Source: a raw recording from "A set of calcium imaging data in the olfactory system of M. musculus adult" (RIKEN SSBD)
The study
In vivo two-photon GCaMP imaging of sensory neurons, their axon terminals in the olfactory bulb, and mitral/tufted cells. It compares activity during nasal airflow (natural breathing, artificial sniffing or continuous flow) and during odors at several dilutions.

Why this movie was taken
It is one odor trial of a series, phenethylamine at 1:1000 (dilution inferred from the file name), in a living, tracheotomized mouse with artificial sniffing, one cycle per 0.6 s (inferred). GCaMP3 reports calcium in mitral/tufted cells, inferred to be dendrites in glomeruli; genotype is not given. Both panels show the same 509 x 509 µm field. Left: fluorescence (gray). Right: dF/F against the mean of 48-53 s; black no change, red to yellow to white increase, blue to cyan decrease. The 88 frames are 0.429 s apart (3-frame running mean) and cover 39.9-77.3 s of an 81 s recording. Odor times were not recorded; onset near 55 s is inferred from other trials' signal timing. Motion, bleaching and detector offset are uncorrected. Single sniffs are not resolved, and fast flicker or banding may be aliasing.

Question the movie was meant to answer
Does mitral/tufted fluorescence change around the inferred odor time, and if so where, in which direction and for how long?

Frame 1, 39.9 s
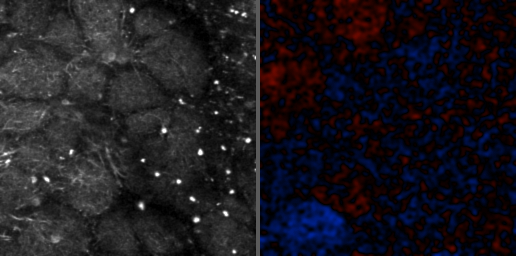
The dorsal olfactory bulb is idling between odors here, and its glomeruli are not all at the same level of activity. The rounded patches of neuropil, roughly 70 to 130 µm across and separated by dark rims, are probably glomeruli filled with GCaMP3-bearing mitral/tufted dendrites, with fine processes running through and between them. The compact bright spots, mostly outside the clearest glomeruli, may be cell bodies or autofluorescent material; one frame cannot tell.

In the mouse, each glomerulus collects axons of sensory neurons expressing one odorant receptor. Those axons release glutamate onto mitral/tufted dendrites, while local inhibitory neurons restrain both sides. Airflow alone can drive this circuit, partly because sensory neurons also respond to mechanical stimulation [PMC7378796]. The trial asks which glomeruli phenethylamine, an amine, excites or suppresses on top of sniff-driven activity.

About 15 s before the inferred odor onset, most of the field sits near its 48–53 s baseline, with only fine-grained noise. One glomerulus-sized domain is about 8% below its later level, while at least two others are 4–5% above theirs. Opposite signs in separate domains argue against uniform bleaching. One frame cannot show how fast these levels change, but airflow-locked input reaching glomeruli at different sniff phases would fit. Such swings should stand out here because this first frame averages fewer scans, and repeat trials start with a partly different set of domains high or low. These are not odor responses.

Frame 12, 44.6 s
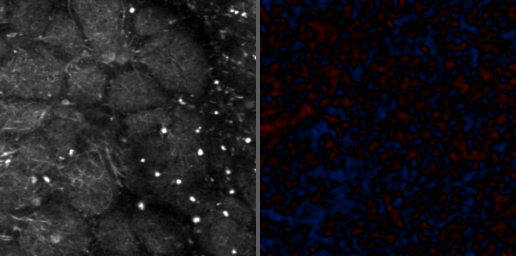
The glomeruli return toward a common resting level, and their early divergence proves brief. The strongly low glomerulus recovers from about 8% below rest to about 1% within a second, dips weakly again around 41.6 s, and is only slightly low by 44.6 s. The two raised domains also fade to near baseline by 40.8 s.

Other glomeruli take small turns: a compact one in the upper cluster is raised by 3–4% at 40.8–41.2 s, and one beside the topmost glomerulus by up to 5% around 42.0–42.9 s. The glomerulus with conspicuous fine processes makes the largest excursion, falling about 6% below baseline at 42.0 s, and sits slightly low in several other frames. Since these changes respect glomerular borders, they probably reflect mitral/tufted dendrites sharing receptor-specific input and local inhibition. Bursts of spontaneous or airflow-driven input, followed by calcium clearance, would fit, but sniff aliasing could create similar waxing and waning. Most are barely above noise, so they mainly show how far a pre-odor glomerulus can wander: here about 6% downward without any odor.

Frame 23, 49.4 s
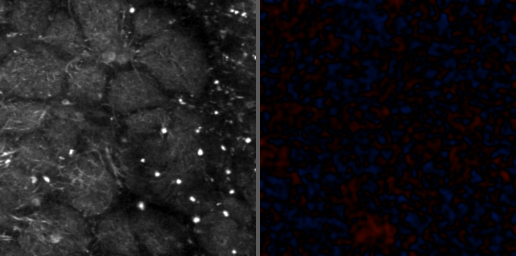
Individual glomeruli keep taking brief turns away from rest. The compact glomerulus in the upper cluster is faintly raised from 45.1 to 46.8 s and back near baseline by 47.6 s. The glomerulus with conspicuous fine processes stays slightly low until about 46.8 s, reaches rest by 47.2 s, dips again at 48.1 s and is slightly raised by 48.5–48.9 s.

Along the lower edge, neighbours diverge. At 48.5 s two glomeruli are raised while the one between them is low; by 49.4 s that middle one is raised and the others have faded. Bleaching or a field-wide brightness change would not reverse the sign between neighbours. Separate receptor-specific inputs could, perhaps with lateral inhibition, which this movie cannot demonstrate. Glomeruli driven at different sniff phases are an alternative: at this frame rate, a 0.6 s rhythm would alias to about 1.5 s. That fits the fine-process glomerulus and the large lower-left one, but the middle lower-edge glomerulus shows little of this rhythm before the odor, so its turn may be a separate, slower fluctuation. Its dip may also be exaggerated because its later rise falls inside the baseline window. All this precedes the inferred odor.

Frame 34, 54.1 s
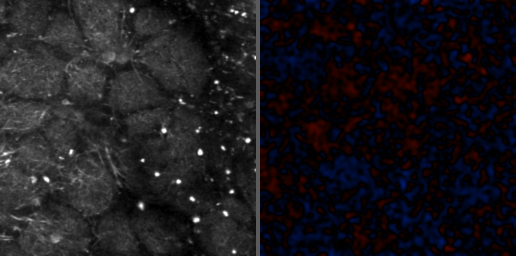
Glomeruli keep fluctuating weakly in both directions, with no sustained response up to about 1 s before the inferred odor onset. The middle glomerulus at the lower edge returns to rest by 50.2 s. A small glomerulus in the upper cluster rises at 51.5 s, peaks near 6% at 51.9 s, and is back at rest by 52.8 s. The large lower-left glomerulus, which was low when the clip began, dips about 4% at 53.6 s and recovers within a frame.

The glomerulus with conspicuous fine processes reverses repeatedly: slightly raised at 50.2 s, low at 51.1 s, raised at 51.9 and 53.2 s, and low over its upper part by 54.1 s. That spacing is close to the 1.5 s alias expected from 0.6 s sniffs, and the same periodicity appears there before odor in two repeat trials, which strengthens the idea that airflow-locked input drives these mitral/tufted dendrites. Because each frame averages three scans, the true sniff-to-sniff swing is probably several times larger than the 2% seen.

At 54.1 s, two neighbouring upper glomeruli and one on the left are mildly raised while the large upper-left glomerulus is slightly low. This mixed pattern resembles earlier wandering, so it is not yet evidence of phenethylamine.

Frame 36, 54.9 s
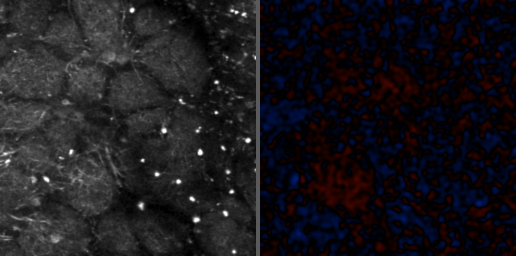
The glomerulus with conspicuous fine processes swings from below rest to its clearest rise in several seconds, but the swing continues its earlier rhythm and is not yet an odor response. Its dendrites are low over the upper part at 54.1 s, faintly raised at 54.5 s, and raised across most of the glomerulus by 54.9 s. Its highs at 50.2, 51.9, 53.2 and 54.9 s average about 1.6 s apart, close to the expected sniff alias. Mitral/tufted dendrites there are probably following airflow-locked input. Because frames are averaged in threes, early odor input could already contribute; a rise that outlasts the next expected low would favor phenethylamine.

Elsewhere, the raised left glomerulus fades by 54.9 s, the large upper-left one recovers, and the fibre-rich one below it turns low from 54.5 s. Of the two raised upper neighbours, one weakens while the other persists. Such staggered, glomerulus-by-glomerulus turns fit different inputs or sniff phases better than field-wide drift.

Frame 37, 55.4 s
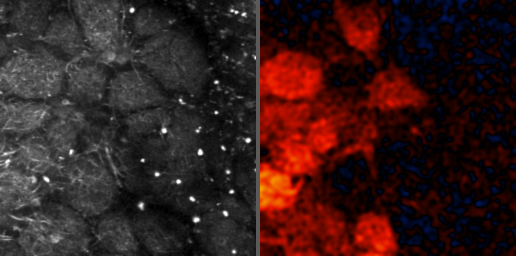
The odor response has probably begun: from one frame to the next, mitral/tufted dendrites in many glomeruli across one half of the field raise their calcium together, far beyond any earlier wandering. GCaMP3 climbs most in the glomerulus at the left edge, by about 40%, and by 15–25% in the large upper-left, top, central upper and one lower-edge glomeruli, and the raw fluorescence brightens too. Because each frame averages its neighbours, the true start could lie up to one scan later, near 55.8 s. The fibre-rich glomerulus that was low at 54.9 s reverses to a moderate rise. Fine processes between glomeruli also light up, probably dendrites of activated cells.

Receptor-specific drive explains the sharp borders: the compact upper glomerulus stays near rest among active neighbours, as does the large one beyond the central upper glomerulus. Motion would hardly spare whole glomeruli this way. At 1:1000, phenethylamine probably recruits many receptor types. In other mouse work it is a preferred ligand of the amine receptor TAAR4, whose glomeruli lie in the dorsal bulb [PMC9352350]; this movie cannot say which glomerulus, if any, is theirs.

The glomerulus with conspicuous fine processes falls back to about rest, so its 54.9 s rise was not the start of a sustained response. Suppression there is not shown.

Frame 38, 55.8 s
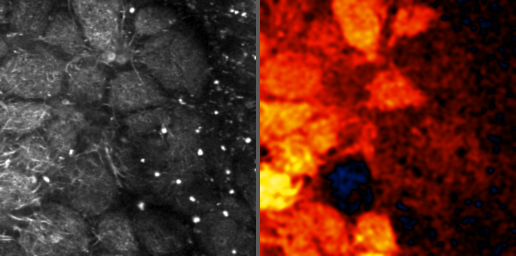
Mitral/tufted dendrites drive calcium higher across the responding half of the field, and recruitment now spreads to glomeruli that were silent one frame earlier. GCaMP3 is strongest in the left-edge glomerulus, but its equal steps here and at 55.4 s are what frame averaging makes of one abrupt jump. The responding lower-edge glomerulus climbs in the same way. Recruitment elsewhere is really later: the small upper glomerulus right of the top one goes from rest to about 35%, and the corner glomerulus and the one left of the top also join in. The fibre-rich one makes a larger step than the large upper-left one, which had led it. Glomeruli therefore differ in timing as well as strength, probably through receptor affinity or sniff phase.

The glomerulus with conspicuous fine processes drops a few percent below rest as a whole. Stray light from brightening neighbours would mask a decrease, not create one. Suppression by the odor is possible, but the dip is no deeper than before the odor and comes where its sniff rhythm predicts a low. If it is suppression, less glutamate release from sensory axons is at least as likely as direct interneuron inhibition: in other mouse work, suppressed mitral/tufted calcium was nearly always matched by suppressed glutamate input [PMC8059884].

The compact upper glomerulus and the large one beyond the central upper glomerulus rise by about 15% and 9%, perhaps from weak input or out-of-focus neuropil.

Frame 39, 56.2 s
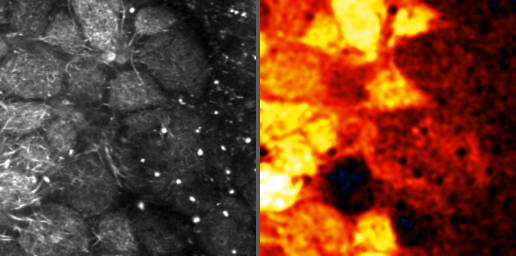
Excitation is still building in the late-recruited upper glomeruli, while the first responders have probably levelled off. The glomerulus just left of the top one surges from about 26% at 55.8 s to 75%, and the small one right of the top more than doubles; both now near their strongest neighbours. The top, central upper and fibre-rich glomeruli climb as well. The left-edge and responding lower-edge glomeruli rise further too, but in steps that averaging alone would give after one abrupt jump. Repeated sniffs probably add glutamate release and calcium faster than calcium clears in the late group, or their receptors need more odor to accumulate; GCaMP3's own kinetics also slow the apparent rise.

The broad, dim area right of centre rises weakly and diffusely, perhaps from weakly driven or out-of-focus neuropil. Many compact bright spots there stay dark in dF/F, favouring autofluorescent material or inactive cells. The bright body where processes converge below the top glomerulus does rise, by nearly 90%. It is ring-shaped with a darker centre and roughly 17 µm across, so it is probably the soma of a tufted or other juxtaglomerular cell.

The glomerulus with conspicuous fine processes is back near rest overall, with a low core. Its earlier rhythm, or stray light from neighbours, could explain this, so lasting suppression is unproven.

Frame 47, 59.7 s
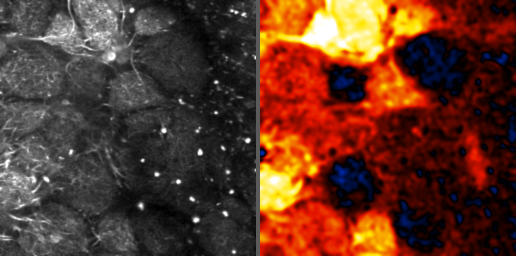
Phenethylamine's broad first wave now splits into sustained excitation, early decline and weak suppression. Most responding glomeruli peak near 56.7 s and then lose calcium at very different rates. By 59.7 s the fibre-rich one and a small left one have lost about 70% of their rise, the large upper-left and upper left-edge parts nearly half and the central upper one about 40%, while the top one has lost only some 15%. The one left of the top glomerulus climbs longest, overtaking the left-edge one by about 57.1 s and peaking near 57.5 s in raw fluorescence before a gradual decline. The corner glomerulus simply holds. Such different time courses suggest glomerulus-specific adaptation of sensory input or recruited inhibition, rather than odor loss alone; in other mouse work, glutamate input to mitral/tufted dendrites already shows adapting, steady and facilitating forms [PMC8059884].

The compact upper glomerulus reverses from a 20% rise to below rest by about 58 s and stays there. The large glomerulus beyond the central upper one loses its 15% rise and settles at most 2–3% below rest. The glomerulus with conspicuous fine processes averages 3% below rest through 59.7 s, outlasting its sniff rhythm, so suppression there is plausible but small. Delayed interneuron inhibition would fit these decreases, as would reduced glutamate release; fading stray light may also have unmasked them.

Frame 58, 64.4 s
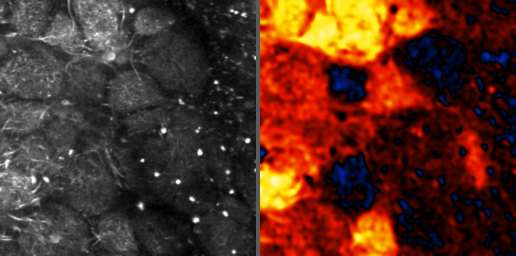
Mitral/tufted dendrites have settled into a prolonged, glomerulus-specific response, with excitation and suppression coexisting about 9 s after the inferred onset. The glomerulus left of the top one falls gradually until about 63.5 s and more clearly by 64.4 s, and the top one declines more slowly and stays high. The corner glomerulus beyond them climbs from about 53 to 69% instead, so the active group becomes more even. A narrow strip of fibrous neuropil flanking the broad dim area also creeps upward, from about 20 to 26%. The central upper glomerulus and the left-edge cluster weaken; the responding lower-edge one holds near 60%. Opposite slow trends argue against bleaching or uniform odor decline, and suggest that receptor adaptation and inhibition differ between glomeruli.

The compact upper glomerulus remains below rest throughout and slowly deepens, far longer than the sniff alias, so its suppression is sustained. The glomerulus with conspicuous fine processes also averages about 3% below rest, but a low nearly as deep lasted from about 41 to 47 s without odor, and one of two repeat trials shows almost no decrease, so suppression there is weaker evidence. Ongoing interneuron inhibition would fit both, as would reduced airflow-driven glutamate release. The large glomerulus beyond the central upper one stays about 2% low.

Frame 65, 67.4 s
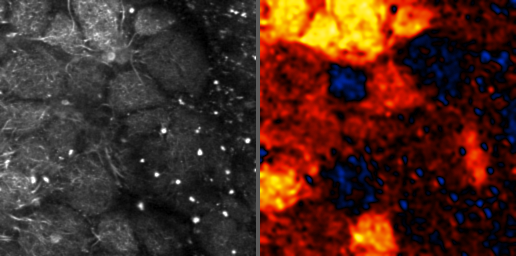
Phenethylamine's excitation is shrinking in many glomeruli, weak and strong alike, while part of the upper group holds. Mitral/tufted dendrites in the large upper-left glomerulus lose calcium gradually and then more quickly, to about half of their 64.4 s level by 67.4 s. The fibre-rich, lower-left and left-edge glomeruli decline slowly and then drop at 67.4 s; the left-edge one, still among the strongest, goes from about 74 to 60% in that single step. The corner glomerulus and the fibrous strip beside the broad dim area do not fall, the one left of the top falls from about 95 to 83%, and the top and responding lower-edge ones decline only modestly. Adaptation or inhibition differing between glomeruli would fit. The late, shared step on the left could mark the start of odor offset, but one frame could also be a sniff-alias low.

The glomerulus with conspicuous fine processes wavers between about 1 and 5% below rest, with no clear trend. This is the range of its sniff rhythm, so neither easing nor deepening of suppression can be claimed. The compact upper glomerulus drifts slightly lower and stays firmly below rest, so its restraint is probably separate.

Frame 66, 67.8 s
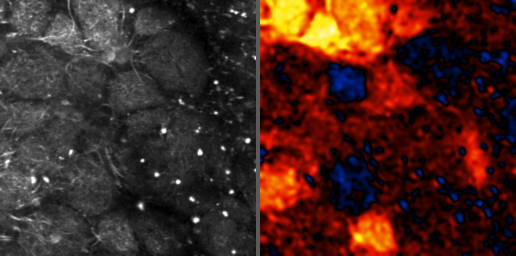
Phenethylamine-driven excitation now falls in strong glomeruli too, in a second consecutive shared step. Mitral/tufted dendrites in the top glomerulus lose about a quarter of their calcium rise in this frame, and those in the small one to its right over a third. The left-edge glomerulus drops further, and the large upper-left one approaches rest, with scattered points below it. Reduced odor drive, with calcium clearing between sniffs, would fit, but two frames could still lie within one sniff-alias low.

The decline is selective: the glomerulus left of the top one and the corner glomerulus rise slightly, and the responding lower-edge one barely changes. Perhaps their receptors remain driven longer, or their dendrites receive less inhibition.

The compact upper glomerulus stays suppressed and deepens slightly, perhaps because less stray light reaches it or because its own drive is still falling. The glomerulus with conspicuous fine processes remains a few percent low.

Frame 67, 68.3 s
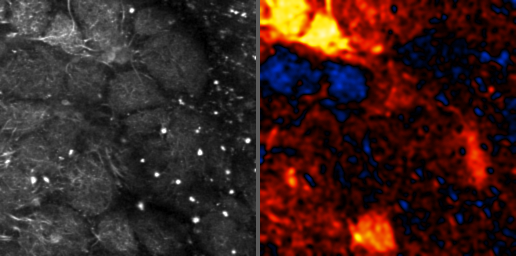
Phenethylamine's drive has probably ended: three successive falling frames carry the top glomerulus from about 76 to 27% and the left-edge one from 60 to 17%, too large a change for a sniff-alias low, and repeat trials drop at nearly the same time. Their mitral/tufted dendrites clear calcium quickly, probably because sensory axons release less glutamate, and frame averaging makes the true drop steeper. The small glomerulus right of the top and the central upper one also weaken. The corner glomerulus, the one left of the top and the responding lower-edge one remain high, perhaps through lingering receptor activation or weaker inhibition.

The large upper-left glomerulus passes from near rest to about 6% below it, stopping near its border. Inhibition outlasting excitation, or airflow drive dampened by adaptation, would fit; fading stray light may help reveal it.

The glomerulus with conspicuous fine processes meanwhile returns to rest or just above it, by a step of a few percent. Losing stray light cannot lift it, and the same small step accompanies odor offset in repeat trials, so release from a weak odor-linked suppression is likely. The compact upper one instead deepens to about 10% below rest, supporting separate control.

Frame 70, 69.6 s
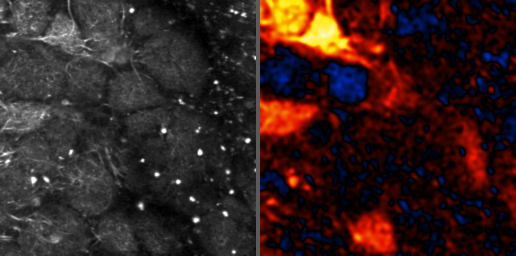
As phenethylamine's drive fades, mitral/tufted dendrites in the fibre-rich glomerulus switch back on, a post-odor rebound. This glomerulus had sunk to about 4% above rest by 68.3 s; its calcium then rises to 23% at 68.7 s, 33% at 69.1 s and 40% by 69.6 s. Its fibres brighten in raw fluorescence and the rise stops at its border, so motion is unlikely, and two repeat trials show it with nearly the same timing, so it is probably tied to the odor rather than spontaneous. Release from odor-recruited inhibition would fit, as would an off-response in its sensory neurons or relief from receptor antagonism as odor clears. Off-responses in mitral/tufted dendrites are known from other mouse work, where their mechanism is also unsettled [PMC13066794].

Other glomeruli go the opposite way. The top one falls to about 16% and levels off above rest, while the small one to its right and patches of the left-edge one pass below it, suggesting lingering inhibition or adapted airflow drive. The corner and lower-edge glomeruli now decline steadily, but the one left of the top stays high.

The large upper-left glomerulus is lowest, about 6% below rest, until 69.1 s, then partly recovers, whereas the compact upper one remains suppressed. The one with conspicuous fine processes stays near rest, supporting its release from suppression.

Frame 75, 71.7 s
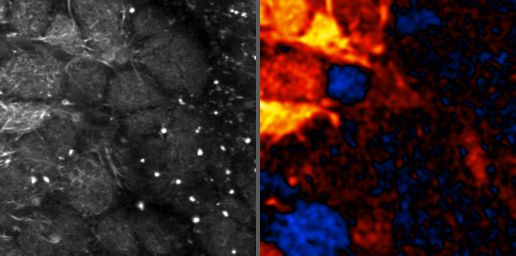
Odor clearance is now producing opposite aftereffects: mitral/tufted dendrites in a second glomerulus rebound while those in another become suppressed. The large upper-left glomerulus passes from below rest at 69.6 s to around rest at 70.0 s, rises faintly by 70.4 s and clearly by 71.7 s, brightening in raw fluorescence. The fibre-rich one below strengthens until about 70.4 s, then mostly holds. Since the upper-left climb continues after that plateau, stray light alone cannot explain it. Glomerulus-specific release from inhibition, or delayed sensory off-responses, would fit.

The large lower-left glomerulus, patchy near rest at 69.6 s, turns low by 70.4 s and uniformly so by 71.3 s, stopping at its border. This steady fall outlasts the expected sniff alias. Interneurons recruited by rebounding glomeruli may contribute, as may reduced sensory drive; timing alone cannot decide.

The responding lower-edge glomerulus fades to a weak rise, the corner one and the one left of the top decline slowly, and the compact upper one stays suppressed.

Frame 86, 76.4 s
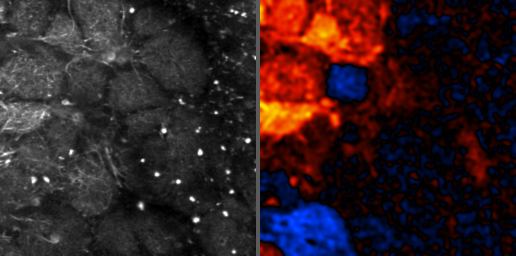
The odor's aftermath is now a slow, lasting redistribution of activity, and one new event stands out: the cell body at the base of the top glomerulus switches on again by itself. After resting near 12–16% since the odor ended, this soma climbs from about 73.4 s and doubles to some 30% by 75–76 s, brightening in raw fluorescence. The neuropil of the top glomerulus changes far less, from about 18 to 22%, so this is mainly the activity of one cell, probably a tufted or other juxtaglomerular cell, and not a rebound of the whole glomerulus. Delayed release from inhibition, or late sensory or local excitation reaching that cell, could cause it; a similar late rise in repeat trials argues against chance firing.

The earlier rebounds persist: the large upper-left glomerulus holds at 20–26%, whereas the fibre-rich one stays strong until about 73.4 s, then weakens. The corner glomerulus and the one left of the top decline. The large lower-left glomerulus sinks to about 18% below rest by 74 s and stays there. It keeps its sharp border throughout, so sustained inhibition or reduced sensory drive is more likely than an alias.

The responding lower-edge glomerulus reaches rest by 72.6 s and ends slightly below it. The small one right of the top recovers only a little, and the compact upper one remains suppressed, so the circuit has not returned to its pre-odor state.

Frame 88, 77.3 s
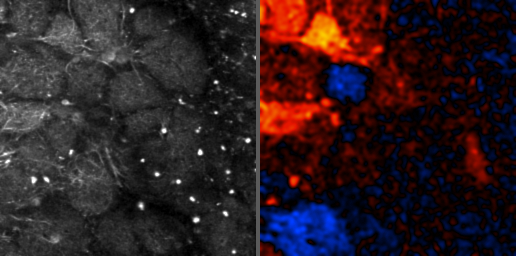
The odor's imprint persists to the end of the clip, with the fibre-rich glomerulus still losing the post-odor excitation it gained. Its mitral/tufted dendrites fall from about 56 to 34%, continuing the decline of the last few seconds. The large upper-left glomerulus drops from 23 to 10% and the top one from 22 to 16%, mostly in the last frame, but this is probably a sniff-locked low, not a collapse of the rebound. The final frame averages fewer scans, so sniff-driven swings are less smoothed; a repeat trial with the same sniff timing shows the same drop, and one shifted by a frame shows no net fall in either. Airflow-locked input thus probably still drives these rebounding dendrites.

The corner glomerulus and the one left of the top, whose odor-evoked excitation had lingered, remain clearly raised, at about 30 and 60%, well below their odor peaks. Their steadiness argues against field-wide dimming and suggests that lingering excitation and rebound are sustained differently. The compact upper and large lower-left glomeruli remain suppressed, by about 12 and 16%. About 9 s after the probable odor end, phenethylamine's effect therefore persists in both directions; the movie stops before full recovery.

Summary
Each glomerulus pools axons from sensory neurons sharing one odorant receptor. These axons excite mitral/tufted dendrites, while local interneurons restrain them; GCaMP3 reports the resulting dendritic calcium. From 39.9 to 54.9 s, individual glomeruli wandered weakly in both directions, several at about 1.5 s intervals, as aliased sniffing predicts. At 55.4 s, many glomeruli rose together, most peaking near 56.7 s, although the one left of the top glomerulus kept climbing to about 57.5 s. The glomerulus with conspicuous fine processes ran a few percent below rest during the odor, and the compact upper one fell below rest from about 58 s. Excitation then declined unevenly and dropped sharply at 67.4–68.3 s, probably as odor drive ended. The glomerulus with conspicuous fine processes recovered, but the compact upper one sank further, to about 10% below rest. The fibre-rich and large upper-left glomeruli rose again from about 68.7 and 70.4 s, the lower-left one sank to about 18% below rest, and a single cell body below the top glomerulus rose again from about 73.4 s. At 77.3 s activity was still altered in both directions.

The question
Mitral/tufted fluorescence clearly changes around the inferred odor time, in both directions and by glomerulus. The onset lies between 54.9 and 55.8 s, allowing for frame averaging. Excitation dominates the glomerulus-rich half of the field; 59.7 s shows it alongside suppressed glomeruli. Broad excitation lasts about 12–13 s, falling by 68.3 s, but two upper glomeruli are still clearly raised at 77.3 s. Suppression lasts at least 19 s in the compact upper glomerulus. In the one with conspicuous fine processes a decrease of about 3% lasts about 12 s, but it is close to pre-odor wandering and nearly absent in one repeat. Two repeat trials of the same odor and field show the same onset, offset and late pattern to within about a frame, so the response is locked to the stimulus sequence. Full duration and the odor itself as cause remain only partly answered, because valve times and a no-odor control are missing and the clip ends before recovery.

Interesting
1. Suppression of the compact upper glomerulus deepens when the odor ends, while the glomerulus with conspicuous fine processes is released. Both turns recur in the repeats, so I am fairly sure of the difference, unsure of its cause. Separate inhibitory circuits or lost airflow drive could explain it; in other mouse work, mitral/tufted suppression usually followed a loss of glutamate input [PMC8059884]. Imaging sensory terminals and mitral/tufted dendrites together, with local GABA-receptor block, would separate input from inhibition.

2. Two glomeruli rebound after excitation falls, about 2 s apart, and do so in all three trials. Sensory off-responses or release from inhibition could produce this; post-odor off-responses are known in mouse mitral/tufted dendrites, with the mechanism unsettled [PMC13066794]. I am confident of the rises and fairly confident that they follow the odor. Varied odor durations, recorded valve times and terminal imaging would test it.

3. The lower-left glomerulus turns from about 50% excitation to 18% below rest within about 6 s of odor end, again in all three trials, so this undershoot is probably odor-evoked and not a chance airflow state. Adapted airflow-driven input, or inhibition from rebounding neighbours, could cause it; I am unsure which. Stopping airflow after the odor, or activating the rebounding glomeruli alone, would separate them.

